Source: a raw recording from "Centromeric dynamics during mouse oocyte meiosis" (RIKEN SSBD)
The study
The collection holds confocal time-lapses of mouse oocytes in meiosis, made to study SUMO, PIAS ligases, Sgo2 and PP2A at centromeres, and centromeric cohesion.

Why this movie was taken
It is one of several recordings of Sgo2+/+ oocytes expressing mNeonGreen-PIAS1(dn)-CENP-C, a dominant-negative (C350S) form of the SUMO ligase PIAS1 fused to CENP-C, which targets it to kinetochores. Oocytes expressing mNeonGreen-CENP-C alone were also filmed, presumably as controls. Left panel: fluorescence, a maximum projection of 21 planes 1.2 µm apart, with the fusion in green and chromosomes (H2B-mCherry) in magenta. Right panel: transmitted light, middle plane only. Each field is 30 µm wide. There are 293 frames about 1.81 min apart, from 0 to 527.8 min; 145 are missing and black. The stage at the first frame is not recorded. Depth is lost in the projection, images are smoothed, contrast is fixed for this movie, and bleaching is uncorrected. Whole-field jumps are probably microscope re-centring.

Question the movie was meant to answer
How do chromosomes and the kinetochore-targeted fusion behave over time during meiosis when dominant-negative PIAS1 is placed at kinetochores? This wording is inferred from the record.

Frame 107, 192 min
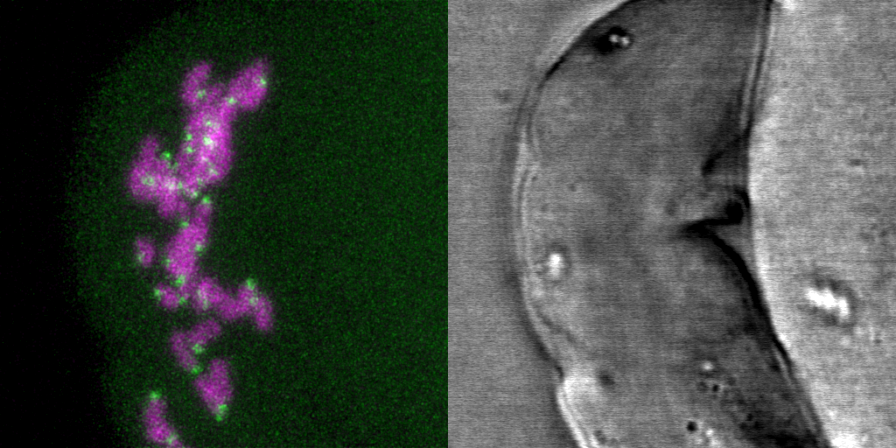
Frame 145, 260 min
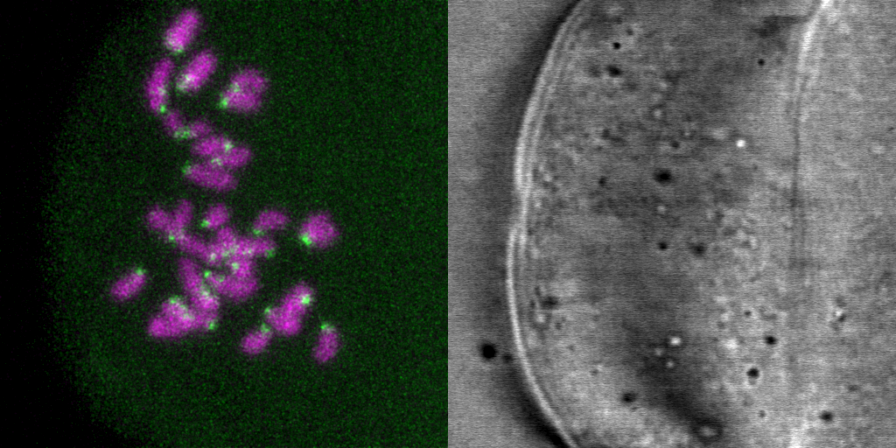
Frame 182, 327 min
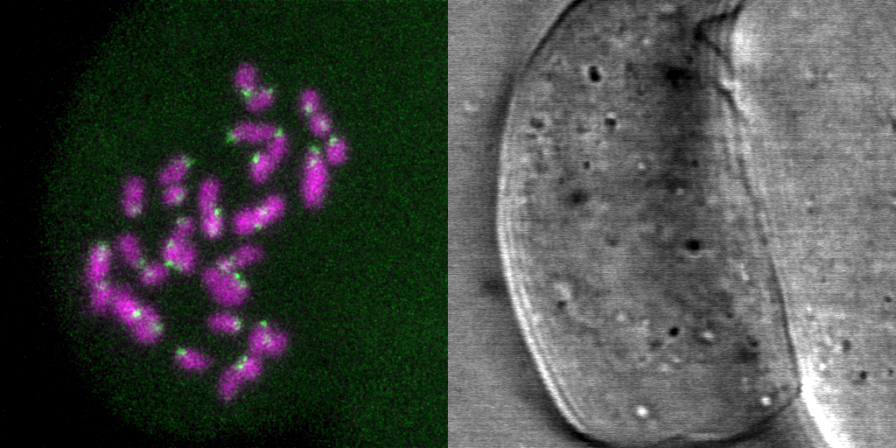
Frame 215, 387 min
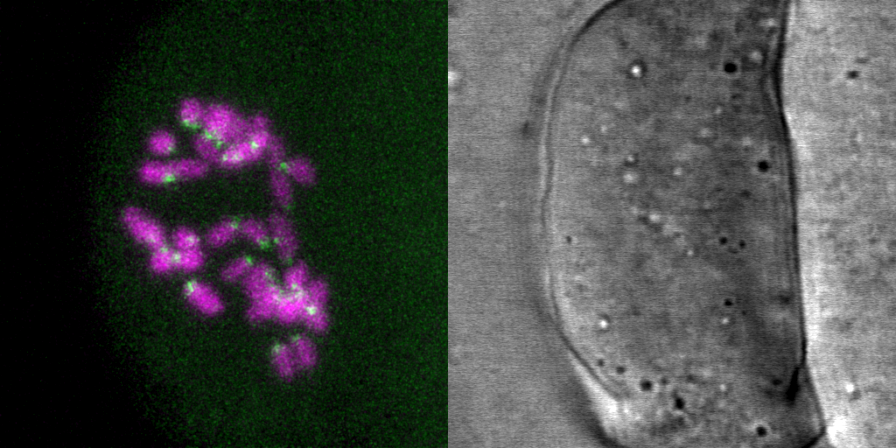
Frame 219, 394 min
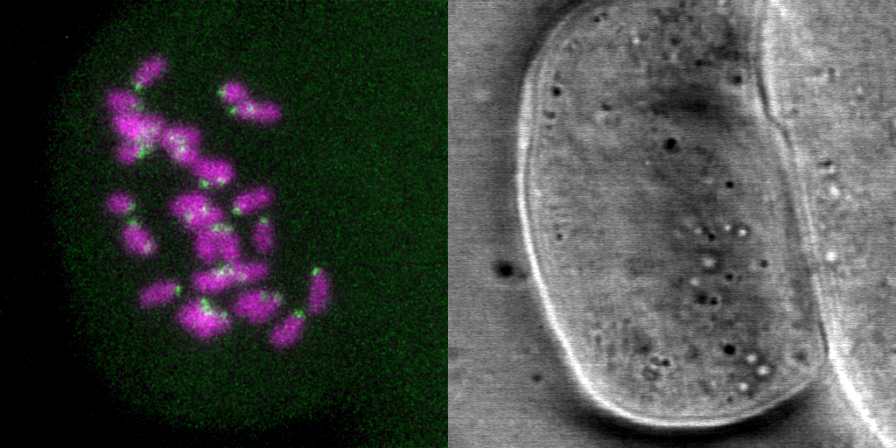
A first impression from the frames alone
Chromatid-sized rods with one centromeric focus appear among apparent dyads, without an anaphase II. Seen: separate thin rods carry one resolved fusion focus near an end; the notes measured about one-fortieth of the set's H2B signal for several at a time. Bodies with foci at a shared junction coexist with them. Known: Sgo2-PP2A should keep sister centromeres joined until anaphase II. Inference: partial, chromosome-by-chromosome loss of centromeric cohesion. Small dyads with unresolved foci remain possible.

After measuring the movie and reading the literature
Sister chromatids part early after meiosis I
In three of three filmed mouse egg cells that finished their first meiotic division with a disabled SUMO enzyme tethered to their centromeres, chromosomes later lay scattered as single rods with one centromere each, although sister halves should stay joined until the second division; no untreated cell was filmed long enough to compare.

What is missing comes first: no CENP-C control continues past anaphase I, no z-stack or cohesin stain is available, and rods could not be followed. Cause and mechanism are therefore untested.

After meiosis I each chromosome should be a dyad, two sister chromatids joined at the centromere until anaphase II. The first reader reported chromatid-sized rods with one centromere focus in an oocyte carrying dominant-negative PIAS1 at kinetochores. That observation holds.

At anaphase I the main oocyte shows V-shaped dyads with close apical foci (frames 39-43). After a compact phase, rods disperse from about 190 min. In frames 111-219, 97 of 115 thin rods carry exactly one focus, 16 carry two or more and 2 none; metaphase I gives no such rods. Of bodies holding 1.3-2.8% of the set's H2B, 55 of 59 have one focus; of those holding 3.8-5.5%, 22 of 26 have two. These are body-frames, not separate chromosomes. Up to four tiny bodies coexist, though only chromosome 19 should be so small as a dyad, and 0 of 46 bivalents were below 2.8%. Single foci are no brighter than those of two-focus bodies (1.01 against 1.06). Totals are 35-40 at 7.5-9 SD, rising to 50 at 6 SD and 53 in frame 127 with a sharper filter.

Premature sister separation is the best reading (0.9). 'Partial, chromosome-by-chromosome' loss is not established. Close mutual pairs make up 50±2% of foci, against 46% for independent points, 57% for half paired and 81% for all paired. But frame 127 and late frames keep some excess, and at 1.5 µm sister spacing the test cannot exclude half pairing. Near-complete loss is about 0.7.

L1 and L3, the only other opened PIAS1(dn) oocytes that divide, also show single-focus rods (89 of 117 and 417 of 538), making 3 of 3. L1's mass fractions did not reproduce the focus step, probably because material lies outside the field. L7 stays in meiosis I. Shared imaging means damage is not excluded as a contributor.

Projection hides rods in clumps and fakes dyads more readily than it fakes single rods.

The likely source, Ding et al. 2018, could not be opened; its title and PMC12436617's summary state the same conclusion, so this is probably the intended phenotype. PMC12436617, the nearest opened paper, shows dyads followed by single chromatids after separase deregulation. Nothing is new in kind. Whether a few chromosomes resist needs the z-stacks.

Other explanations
1. Small intact dyads with unresolved sister foci (0.04). For: 1.2 µm planes, projection, smoothing. Against: several coexist though only chr19 is that small; 0 of 46 bivalents below 2.8%; foci 35-40, not 20; single foci no brighter than those of two-focus bodies.
2. Partial loss with about half the chromosomes still stable dyads (0.2). For: two-focus bodies of 3.8-5.5% are common; excess pairing in frame 127 and late; the pairing test loses power at wide sister spacing. Against: spacing near independent at 0.7-1.1 µm; L1 shows no excess (0.47 against 0.47). Rods cannot be followed between frames.
3. Sisters already separated in anaphase I (0.04). Against: V-shaped dyads with apical close foci, frames 39-43. L1 and L3 were judged by eye only.
4. Damage, phototoxicity or culture ageing as the sole cause (0.1). For: the main cell blebs at 69 min and divides into two large parts; no late control. Against: L1 and L3 do the same, but they shared the imaging, so this is not independent evidence.
5. Anaphase II in missing frames (0.03). Against: about 40 foci stay in one set.
The four failure modes overlap, so these are not meant to sum with the main reading.

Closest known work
Nearest opened: PMC12436617. Same: mouse oocytes, dyads at meiosis I exit, then many single chromatids at metaphase II. Different: the cause is separase lacking cyclin B1 inhibition, and the data are fixed spreads. It also summarises Ding et al. 2018, the same PIAS/SUMO conclusion. What is left as new here: nothing in kind; only a live-film count in this oocyte.
Ding et al. 2018: not opened.
PMC7617652 (opened): single chromatids in human metaphase II where the SGO2 bridge is missing; same end state, other species and cause.
PMC9194678 (opened): cites Ding only.
PMC5612927 (abstract only): Mps1 inhibition impairs cohesion protection in mouse meiosis I.
PMC5454377 (abstract only): premature sister separation in aged mouse eggs with low securin.

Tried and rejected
A 5-MAD focus threshold gave false foci, 44-64 per frame; replaced by off-chromosome SD and varied from 6 to 13 SD. Watershed pieces (9-21 per frame) undercount clumps and were not used for totals. L1 and L3 total foci were not used because material enters and leaves the field. Adjacent-frame montages did not allow rods to be followed. Mass fractions in L1 did not reproduce the one-to-two focus step; rod width and focus number were used instead.
Could the projection have made it? A projection adds overlaps and underestimates clumps, which makes false dyads and raises an isolated rod's fraction, so it works against the finding. It could make false single foci from dyads seen edge-on, or small bodies cut by the end of the stack; the unchanged focus brightness and total near 40 argue against this as the main cause. Missing frames prevent tracking and timing but cannot create rods within a frame.

